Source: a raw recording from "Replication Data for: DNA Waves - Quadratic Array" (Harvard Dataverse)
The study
Cell-free polymer physics. Purified, fluorescently stained DNA solutions are driven by pressure through a microfluidic channel holding a square array of fixed micropillars and filmed. DNA length (1 to about 166 kbp), concentration, buffer and pressure vary between recordings. Nothing is alive or enzymatically active.

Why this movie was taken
It is one condition of many, in a 5 kbp pressure series (10, 20, 50, 100, 500 mbar); it was not chosen for what it shows and may be uneventful. DNA is 422 ng/uL in 5x TE with beta-mercaptoethanol (inferred 3%); nominal pressure 500 mbar, switching times unknown. Single widefield panel, 10x, mid-array (inferred). Grey is DNA-bound dye (YOYO-1 per the paper): brightness roughly follows local DNA amount and illumination; pillars (about 18 µm pitch) and walls are dark. About 1.60 µm/pixel (inferred). 225 consecutive raw frames, 21.0 ms apart, 19 ms exposure, 27.62 to 32.33 s of a 60 s recording. Flow direction is not recorded; fluid can pass several pillars between frames, so motion may blur or alias. Single molecules are not resolved. Contrast is fixed within this movie (gamma 0.8), so brightness is not comparable with others.

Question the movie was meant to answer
At this DNA length, concentration and pressure, how is DNA fluorescence distributed among the pillars, and does it change over time, or not?

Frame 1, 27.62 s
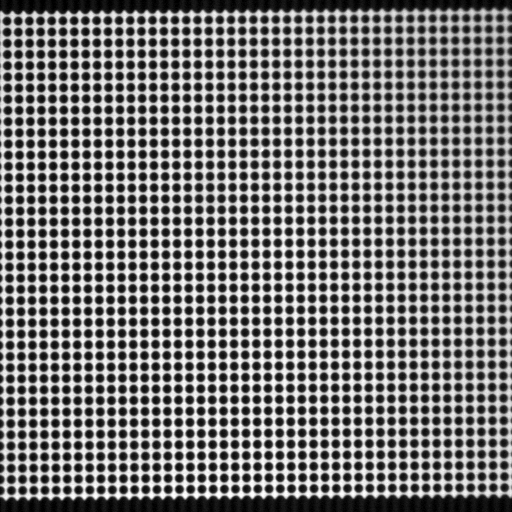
The system is a crowded solution of 5 kbp DNA coils that pressure pushes through a square array of fixed pillars. Each molecule has a contour length of roughly 2 µm and should coil to a few tenths of a micrometre, far smaller than the gaps. At 422 ng/µL, my estimate is that neighbouring coils overlap modestly, so the solution is probably semidilute at most and only weakly entangled. As fluid squeezes between pillars, shear and extension can stretch the coils, while thermal motion recoils them, probably within milliseconds to tens of milliseconds. In studies of longer, concentrated DNA, stretching that outpaces relaxation stores elastic stress and can organise DNA into uneven patterns or waves. The test here is whether short DNA does so at the highest nominal pressure of its series.

Across many pillars the DNA is evenly spread, without bands, but within each repeat it is not: YOYO-1 fluorescence is about 10% brighter in the gaps between successive pillars along the channel than in the throats between neighbouring lanes' pillars. The same solution at 10 to 100 mbar shows the reverse, those gaps being 4 to 10% dimmer. DNA may be collecting in the sheltered gaps, though dye orientation, pillar deformation or optics could contribute. The dimmer end recurs at every pressure, so it is illumination or focus. A bright spot with a dark patch beside it sits between pillars, probably trapped debris. A single frame cannot show whether the solution is flowing.

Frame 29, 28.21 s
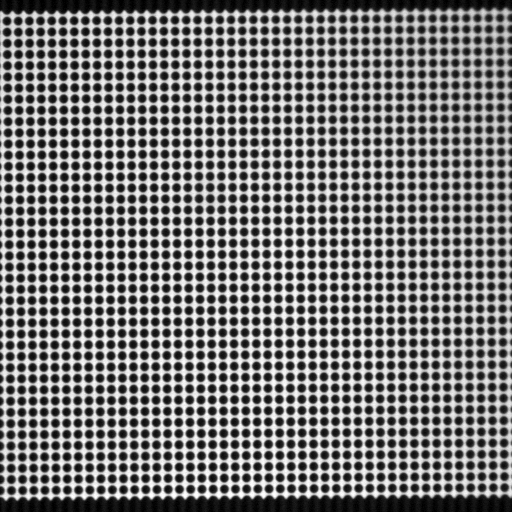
The DNA kept the same distribution over these 0.6 s: YOYO-1 fluorescence fills every gap between pillars in the same repeating way, brighter in the gaps between successive pillars than in the lane throats, and no band or wave forms or passes. The dimmer end kept its place and shape, which fits uneven illumination or focus better than a moving DNA gradient. The bright spot remains between the same pillars, so it is probably stuck there; it does not tell us whether the surrounding liquid moves.

Diffusion alone is unlikely to be erasing pillar-scale patterns. A 5 kbp coil diffuses at roughly a few µm²/s in dilute solution, so by my estimate it would need tens of seconds to cross one 18 µm pitch. More likely, any flow here is not gathering DNA into structures that span pillars, perhaps because these short coils build little collective stress, even if some DNA collects locally beside each pillar. Individual coils could still be stretching, since the dye signal mainly reports DNA amount, and uniform fluid can flow without visible motion.

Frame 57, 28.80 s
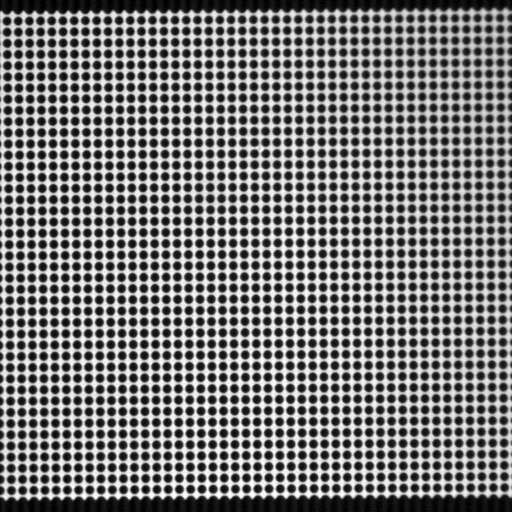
The DNA solution did not visibly change in these 0.6 s: YOYO-1 fluorescence keeps the same level from one repeat of the array to the next, and the fixed bright spot and the dimmer end both persist in place. This state has now lasted about 1.2 s, far longer than the tens of milliseconds I estimated for a single coil to relax, so any elastic pattern that builds up over many relaxation times has had time to appear.

A DNA-rich or DNA-poor zone anchored to each pillar would stay visible however fast the liquid moved, and one candidate is present: the gaps between successive pillars stay about 10% brighter than the lane throats. Lower-pressure recordings of this solution show those gaps as the dimmer ones, so the contrast depends on conditions and probably on flow, although orientation of the dye or slight pillar deformation could share in it. A slow band spanning many pillars is absent. Pillar-sized patterns carried quickly past could still be smeared within one exposure.

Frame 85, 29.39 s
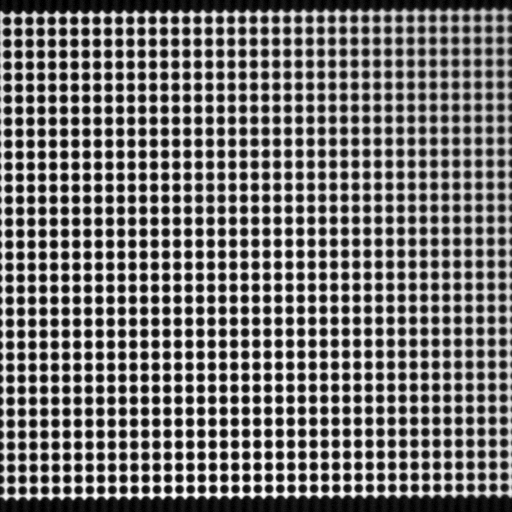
The DNA solution again did not visibly change: YOYO-1 fluorescence repeats evenly from pillar to pillar and out to both side walls over these 0.6 s, with no band or wave, and the bright spot remains in place. About 1.8 s of sampled steadiness strengthens the case against a slow, many-pillar pattern building up in this part of the array.

The steady contrast within each repeat, sheltered gaps brighter than lane throats, neither grows nor fades, so whatever produces it is already in balance. Short coils may also be depleted in a thin layer at each pillar surface, perhaps about as thick as a coil, but that is finer than one pixel, and widefield imaging also averages through the channel depth. The result therefore rules out visible bands across pillars, but not DNA accumulating locally in sheltered gaps, molecular stretching, or depletion right at the pillar surfaces.

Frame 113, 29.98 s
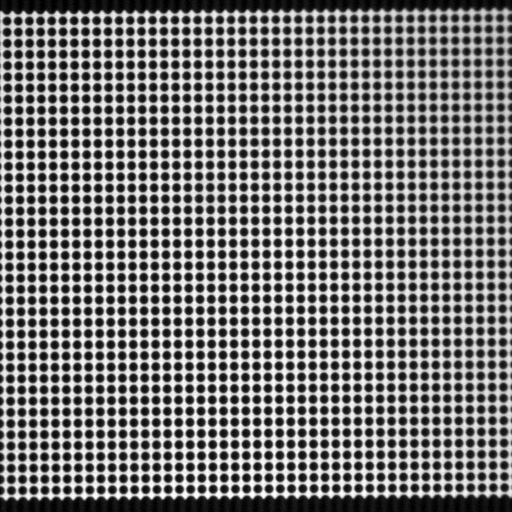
The DNA solution again did not visibly change. YOYO-1 fluorescence keeps its distribution over these 0.6 s, with no band or wave, and even the most changeable part of the array shows nothing beyond frame-to-frame flicker. The steady state has now lasted about 2.4 s.

The overall signal also holds to within about 0.1%, so bleaching of the DNA-bound dye is too slow to see here. Flow that keeps bringing in fresh, unbleached DNA would have this effect, but so would gentle illumination of liquid at rest, so steady brightness is at best a weak hint of flow. If the nominal pressure is indeed driving the liquid, the simplest reading is still that each short coil deforms and recovers largely on its own, with too little entanglement between neighbours to organise bands or waves across many pillars.

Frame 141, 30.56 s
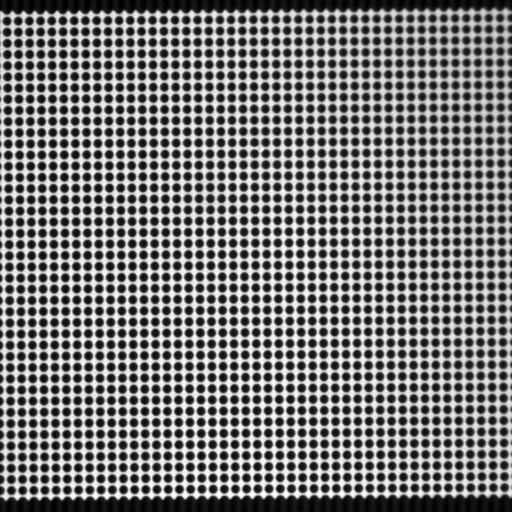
The DNA solution again did not visibly change: YOYO-1 fluorescence keeps the same repeating distribution out to both walls, with no band or wave over these 0.6 s, bringing the sampled steadiness to about 2.9 s.

The array in view is about 0.8 mm long, some 45 pillars. If the liquid moves at a few pillars per frame, which these frames cannot confirm, it would be replaced several times over this period. Each new portion would then have crossed dozens of pillars without its DNA separating into bands, while each sheltered gap keeps the same slight excess of signal over the throats.

That speed also qualifies my earlier suggestion that the coils simply relax too quickly: a molecule would meet a new pillar every several milliseconds, comparable to my estimated relaxation time. Coils could therefore be partly stretched repeatedly, and the lack of large patterns would more likely reflect how little elastic stress short, weakly entangled chains can build together.

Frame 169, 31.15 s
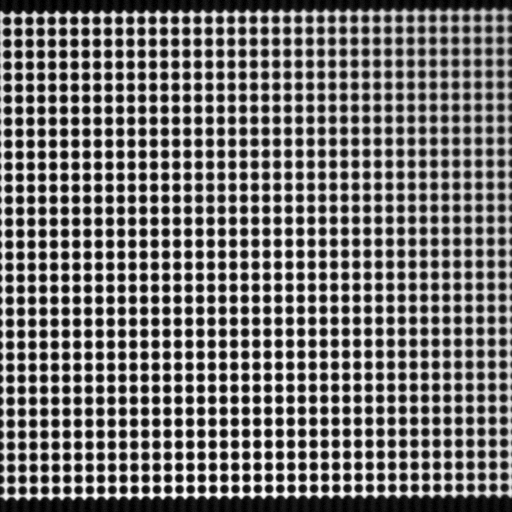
The DNA solution again did not visibly change. YOYO-1 fluorescence keeps its repeating distribution over these 0.6 s, with no band or wave, even where the frames differ most, and sampled steadiness now reaches about 3.5 s.

The bright spot offers one small extra test. It and the dark patch beside it are unchanged, with no visible growth or streamer. If it is stuck material and the liquid is flowing, passing DNA is not visibly building up on it. That would fit short coils, whose roughly 2 µm contour is much less than a pillar's circumference, so they have little length with which to hook or entangle around obstacles; longer DNA could drape over them more readily. This is weak support: the paired bright and dark look more like light bent by debris than pure DNA, and liquid at rest would leave it equally unchanged.

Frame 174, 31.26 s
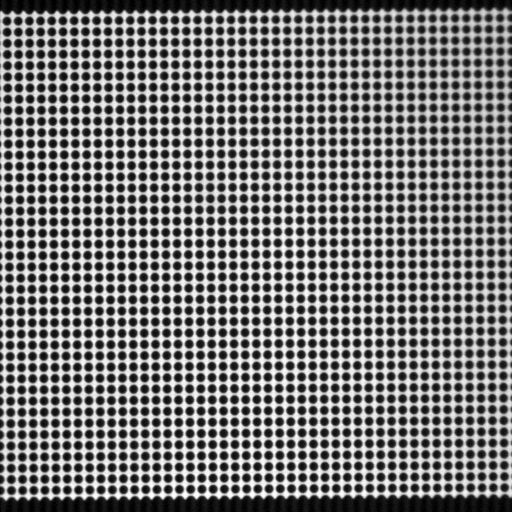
The solution is now visibly flowing: over this 0.1 s a faint streak of extra YOYO-1 signal, 1 to 2% above normal, enters a single lane from the dimmer end and lengthens along it, while the lanes away from it stay unchanged. It lies about a quarter of the channel width from one wall, and it keeps to the lane between two rows of pillars. The trapped spot does not change beyond noise.

A streak confined to one lane is what a DNA-rich parcel or shed material would make when carried along between rows, since the streams dividing around pillars exchange little sideways. Diffusing coils could not spread along a lane this fast. The excess is most simply extra DNA or dye, although aligned DNA could also raise the signal. No comparable change spans many lanes, so this is a local disturbance and not a wave of the whole solution.

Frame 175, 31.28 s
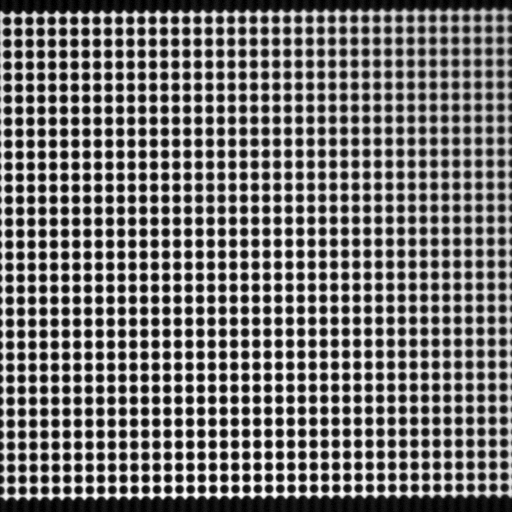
The streak in the single lane lengthens within this 21 ms step: the excess YOYO-1 signal now extends over about half of the view and is strongest, about 3%, at the end where it entered. Liquid is therefore carrying material along the channel from the dimmer end toward the other.

Over one step, by my estimate, a 5 kbp coil diffuses only about half a micrometre, less than a pixel, so only flow could lengthen the streak this fast. The signal rises toward the entering end, which suggests a source still outside the view, perhaps a clump that sheds DNA or dye into faster liquid ahead of it. That source is a guess. The remaining lanes hold their even brightness, so the short coils elsewhere are still carried along without bunching.

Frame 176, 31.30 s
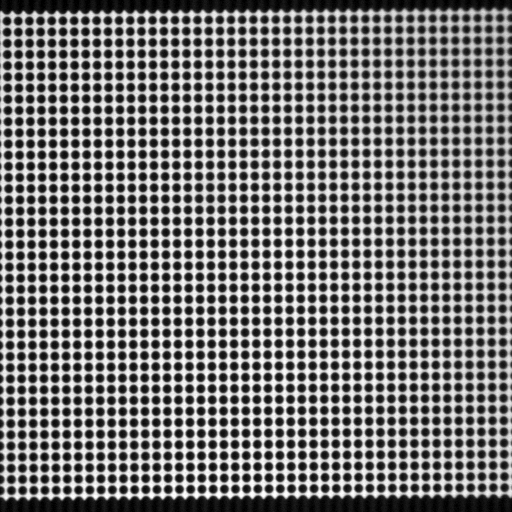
The rear of the streak now enters the view: behind it, YOYO-1 signal in the same lane drops about 2% below normal, so a bright stretch ahead and a dim stretch behind meet at a boundary blurred over several pillars. The boundary is about as wide as an object moving several pillars would smear during the exposure.

This shape suggests that something is travelling down the lane at the boundary, with DNA or dye carried forward ahead of it and thinner solution left behind it. A large, slow particle that partly fills the lane could disturb the surrounding DNA in this way, but no particle is resolved, and flow-induced alignment of DNA could also change the brightness. The adjacent lanes show the same pair of changes about a third as strongly, so the disturbance reaches sideways past one row of pillars. The shading toward the dimmer end stays fixed while the streak moves, which confirms that it is not carried with the liquid.

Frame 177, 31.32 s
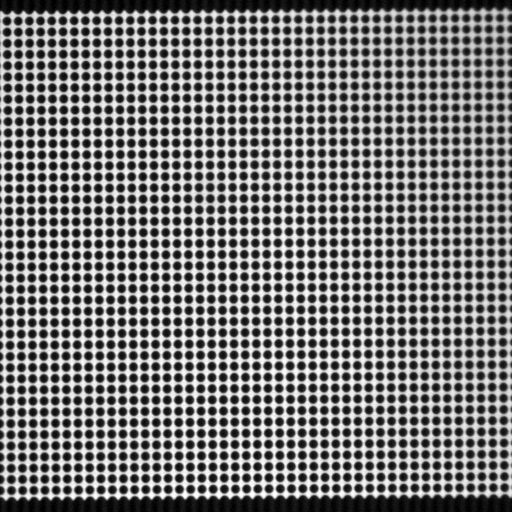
The boundary between the bright and dim stretches moves about seven pillars down the lane in this 21 ms step. That is close to 6 mm/s, the first direct sign here of how fast the pressure carries material past the pillars, and it runs away from the dimmer end. The excess YOYO-1 signal stays ahead of the boundary and the deficit follows it, so the pattern travels as a unit.

At that speed a molecule carried with it passes a pillar every 3 ms or so, close to the relaxation time I estimated for a 5 kbp coil, so coils are probably stretched repeatedly and seldom recoil fully. Even so, lanes away from the streak show no bands. Because the 19 ms exposure fills about nine-tenths of each step, a gap-sized structure moving this fast would be averaged along its lane, which is why the streak has no finer detail.

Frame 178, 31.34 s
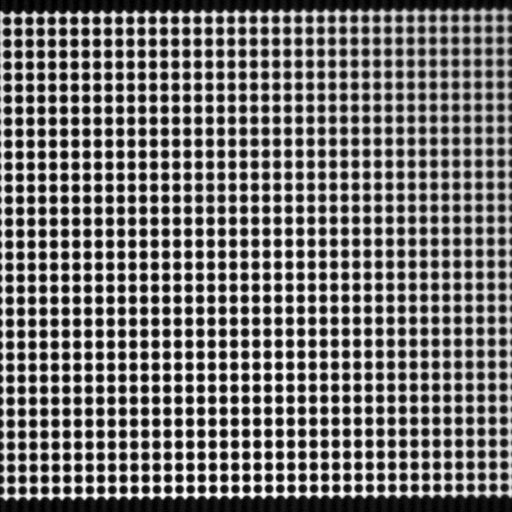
The travelling boundary advances by about the same distance again, so the pattern keeps a steady speed and stays in its lane. The bright stretch ahead of it weakens gradually over some 0.4 mm, and the dim stretch behind recovers over a shorter distance.

The two kinds of gap offer a further check. With liquid running along the channel, lanes between rows of pillars carry the fast stream, while gaps between successive pillars in a row are sheltered and slow. They are not equal: the sheltered gaps read about 10% brighter than the lane throats, throughout the array. At 50 and 100 mbar the same gaps are about 10% dimmer than the throats, resembling the DNA-depleted dead zones reported at pillars for longer DNA (PMC10603618). At this pressure short DNA may instead be collecting in the sheltered zones, perhaps in slow recirculation, although orientation of the dye or pillar deformation could contribute.

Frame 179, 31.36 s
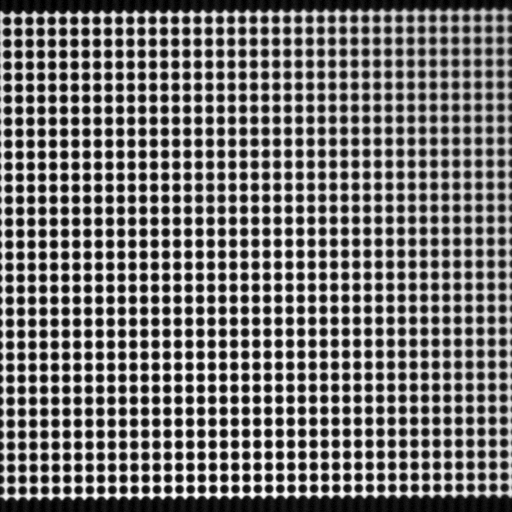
The disturbance is now halfway along the view, still moving at about 6 mm/s in one lane, with extra YOYO-1 signal ahead of its boundary and less behind. Neighbouring lanes carry a fainter version in step with it, while the rest of the array holds steady.

The steady speed tells us that the driving flow is not pulsing over these steps. The pattern also hardly spreads sideways while crossing more than 20 pillars: streams divide and rejoin at each pillar, but laminar liquid mostly returns to its own lane, and diffusion is too slow to mix lanes in a tenth of a second. That makes a single lane a good tracer of flow direction. A parcel of altered solution persists for dozens of pillars, so the lack of such parcels elsewhere means the short coils are not producing them on their own at visible contrast.

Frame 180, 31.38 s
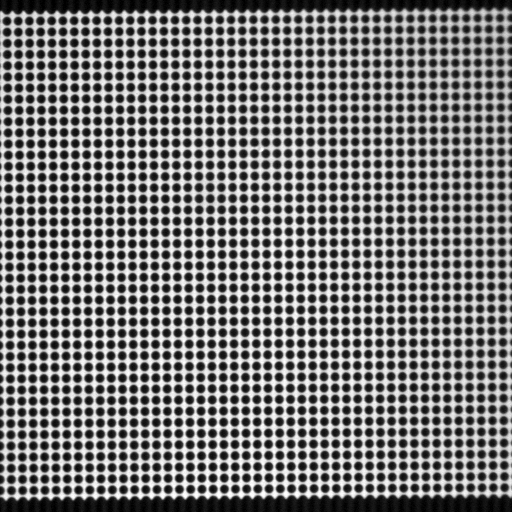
The travelling boundary passes the middle of the view and moves on at the same speed, leaving a dim stretch of solution behind it in its lane. Elsewhere the DNA distribution does not change.

The pillar margins are informative too. YOYO-1 signal is higher against the upstream and downstream faces of each pillar than against its flanks, and the two faces differ from each other by only a few per cent, so there is no one-sided cap. That is the pattern expected if DNA lingers where flow divides and rejoins, and it differs from the lower-pressure recordings, where the sheltered gaps are the dimmer ones. DNA stuck firmly to the surface would more probably coat the whole margin. Stretched, aligned chains there, or a small change in pillar shape, could produce some of the same contrast, so accumulation of short coils in these zones is probable but not proven.

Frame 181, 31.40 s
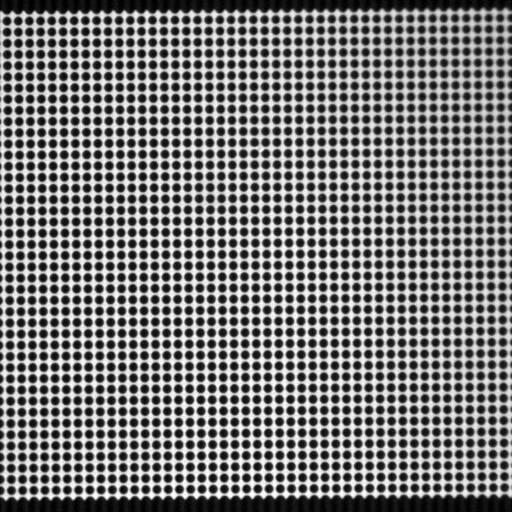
The disturbance nears the far end of the view, its boundary still advancing about seven pillars per step with the bright stretch ahead and the dim stretch behind. The rest of the array shows no change larger than flicker.

The lanes beside the side walls add one comparison. In other channel flows, stretched polymers can drift sideways, away from walls, and leave a depleted layer. Here the outermost lanes are within a few per cent of neighbouring interior lanes, so no wall depletion a lane wide is visible even though material is crossing the array at about 6 mm/s. Short coils probably drift too little for that, and streams dividing and rejoining around pillars might also limit it. A thinner depleted layer would escape notice.

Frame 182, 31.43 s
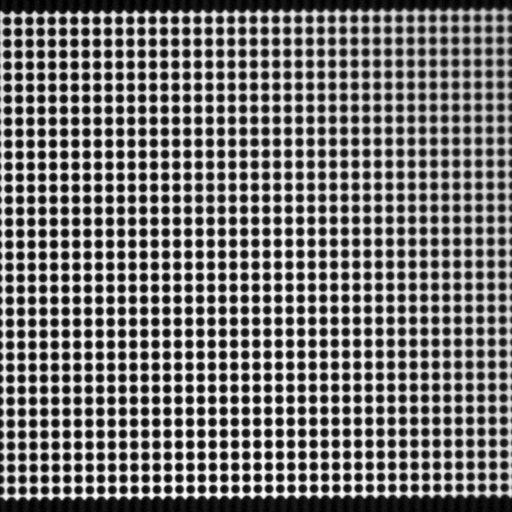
The boundary reaches the far end, so nearly all the extra YOYO-1 signal has left the view and the lane behind is slightly dim. It crossed the view in about a seventh of a second, which gives a sustained speed near 6 mm/s.

The uniformity of the other lanes has a simple physical basis. Liquid that enters evenly mixed stays evenly mixed however its streams divide and rejoin around pillars, because an incompressible flow cannot concentrate what it merely carries. A pattern needs DNA to move relative to its solvent, for example if elastic stress in stretched chains pushes them across streamlines. The single streak is better explained by something that arrived from upstream, since it entered already formed. The fixed excess in the sheltered gaps, if it is DNA, would need such relative motion, so short coils may separate locally without organising across pillars.

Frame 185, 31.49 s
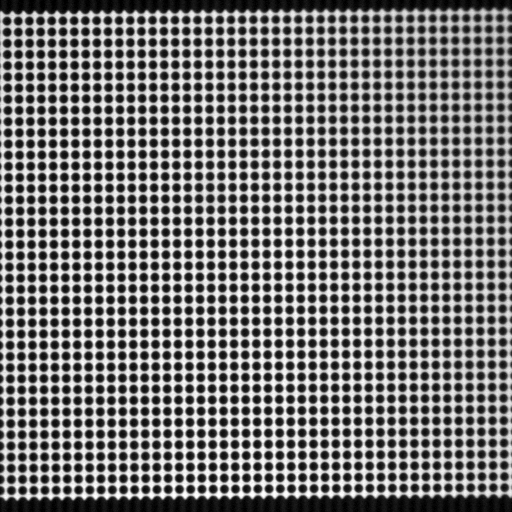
The lane that carried the disturbance is recovering: over these 63 ms its YOYO-1 deficit weakens from about 2% to about 1% as fresh solution follows. The other lanes and the trapped spot do not change.

The recovery shows how quickly flow renews the solution, far faster than diffusion could. It also limits claims about flow stability. In other polymer solutions, elastic stress can make streams around pillars waver or become chaotic while concentration stays even, and swapping one evenly stained parcel for another leaves the dye signal unchanged. The straight path of the recent streak argues against strong sideways wandering in that lane at that moment, but it samples only one lane. Weak collective elasticity remains a probable explanation for the lack of bands, not a measured one.

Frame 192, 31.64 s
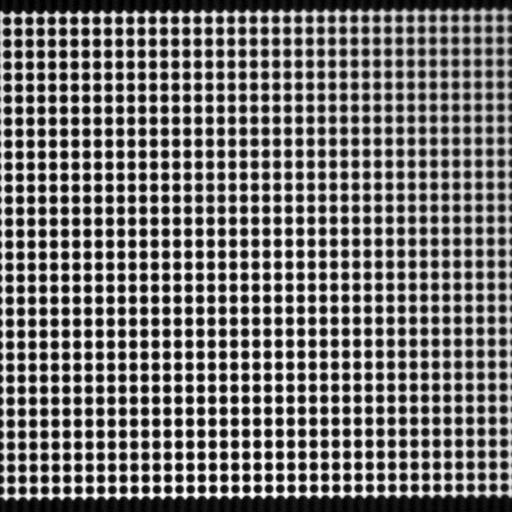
A second, smaller streak now runs down a lane near mid-channel, entering from the dimmer end late in these 0.15 s. Its YOYO-1 signal is about 2% above normal, and it advances about nine pillars per step, near 8 mm/s. Its length matches the distance it would travel during one exposure, so it is probably a compact bright particle, such as a small DNA aggregate, drawn out by blur. It has no dim stretch behind it, unlike the earlier, slower disturbance, so it probably moves with the liquid and disturbs it little.

No wave forms at this speed. Waves of lambda DNA appeared above about 3 mm/s in a related array (PMC10603618), but the same group reports none for DNA shorter than the row spacing (PMC10893274). The roughly 2 µm contour of 5 kbp DNA is far below the 18 µm pitch. DNA bends over about 100 nm, so each molecule behaves like roughly 17 to 20 stiff links and stretches only about fourfold, which leaves little elastic stress to share.

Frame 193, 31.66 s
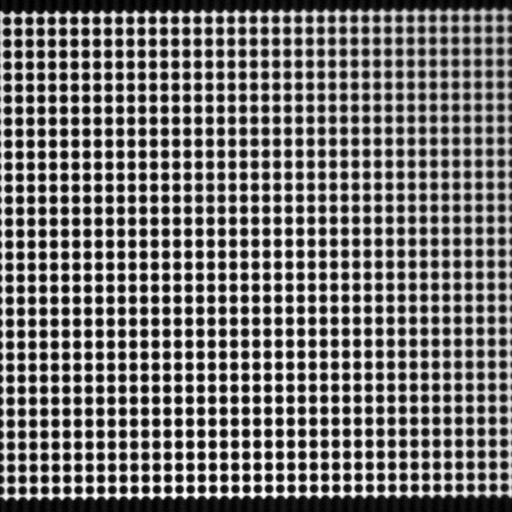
The second streak moves another nine or so pillars along its lane in this 21 ms step, keeping its length and faintness, which supports a compact particle carried at close to 8 mm/s. The rest of the DNA solution and the trapped spot do not change.

The dye could respond to molecular alignment as well as DNA amount. YOYO-1 intercalates between base pairs and lies roughly across the DNA axis, so lining up many segments can alter how strongly it is excited and how its light is collected. If flow aligned the coils much more in fast throats than in sheltered gaps, a fixed brightness difference would appear. There is one, with throats about 10% below the sheltered gaps, so alignment is a real alternative to DNA collecting in those gaps. Polarised imaging has revealed such local alignment of longer DNA at pillars (PMC10893274), and it could separate the two here.

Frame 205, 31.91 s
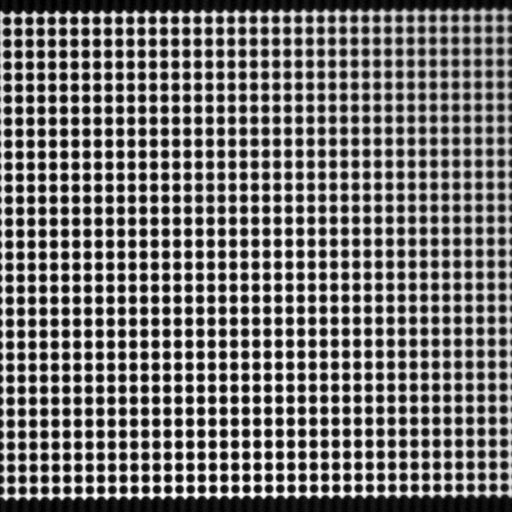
The second particle leaves the view at the start of this 0.25 s, and the DNA solution then stays steady, with no further streak, band or wave. The trapped spot keeps its place.

The particle speeds allow a rough estimate of what the coils experience. At 6 to 8 mm/s, liquid in the few-micrometre throats would be sheared at a few thousand per second. A 5 kbp coil in watery buffer probably relaxes in a few milliseconds, the short end of my earlier range, so coils are probably deformed before they fully recoil. They overlap only modestly, by my estimate one- to threefold, so they are barely entangled and have little means of sharing that stress. Stretching without bands across pillars is therefore plausible, while the sheltered gaps stay brighter than the throats, as they would if coils collected there locally.

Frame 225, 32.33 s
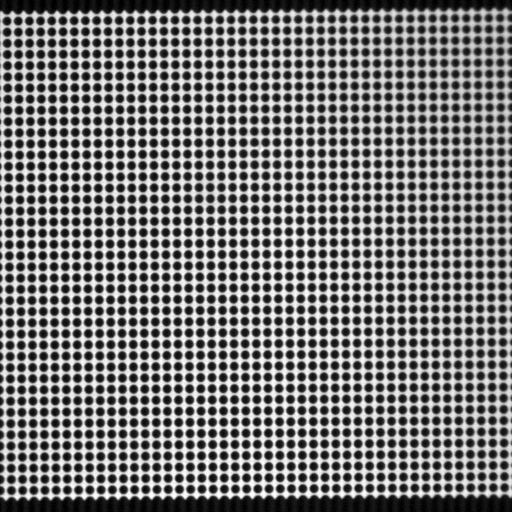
The DNA solution did not visibly change over this last 0.42 s: YOYO-1 fluorescence keeps its repeating distribution, with no band, wave or further streak, and the trapped spot and the shading keep their places. Over 4.7 s the DNA is even from pillar to pillar and steady, apart from two brief streaks carried down single lanes, but within each repeat the sheltered gaps stay about 10% brighter than the lane throats.

This looks like a steady state rather than a pattern slowly starting. The window spans hundreds or more of the coil relaxations I estimated, yet the contrast does not grow. The streaks showed flow at 6 to 8 mm/s, so 5 kbp coils probably stretch and recoil individually, too short and too little overlapped to pull one another into waves. Whether they collect in the sheltered gaps remains likely but unproven; polarised imaging would separate DNA amount from orientation, and longer DNA at matched concentration and speed would test whether chain length sets the limit.

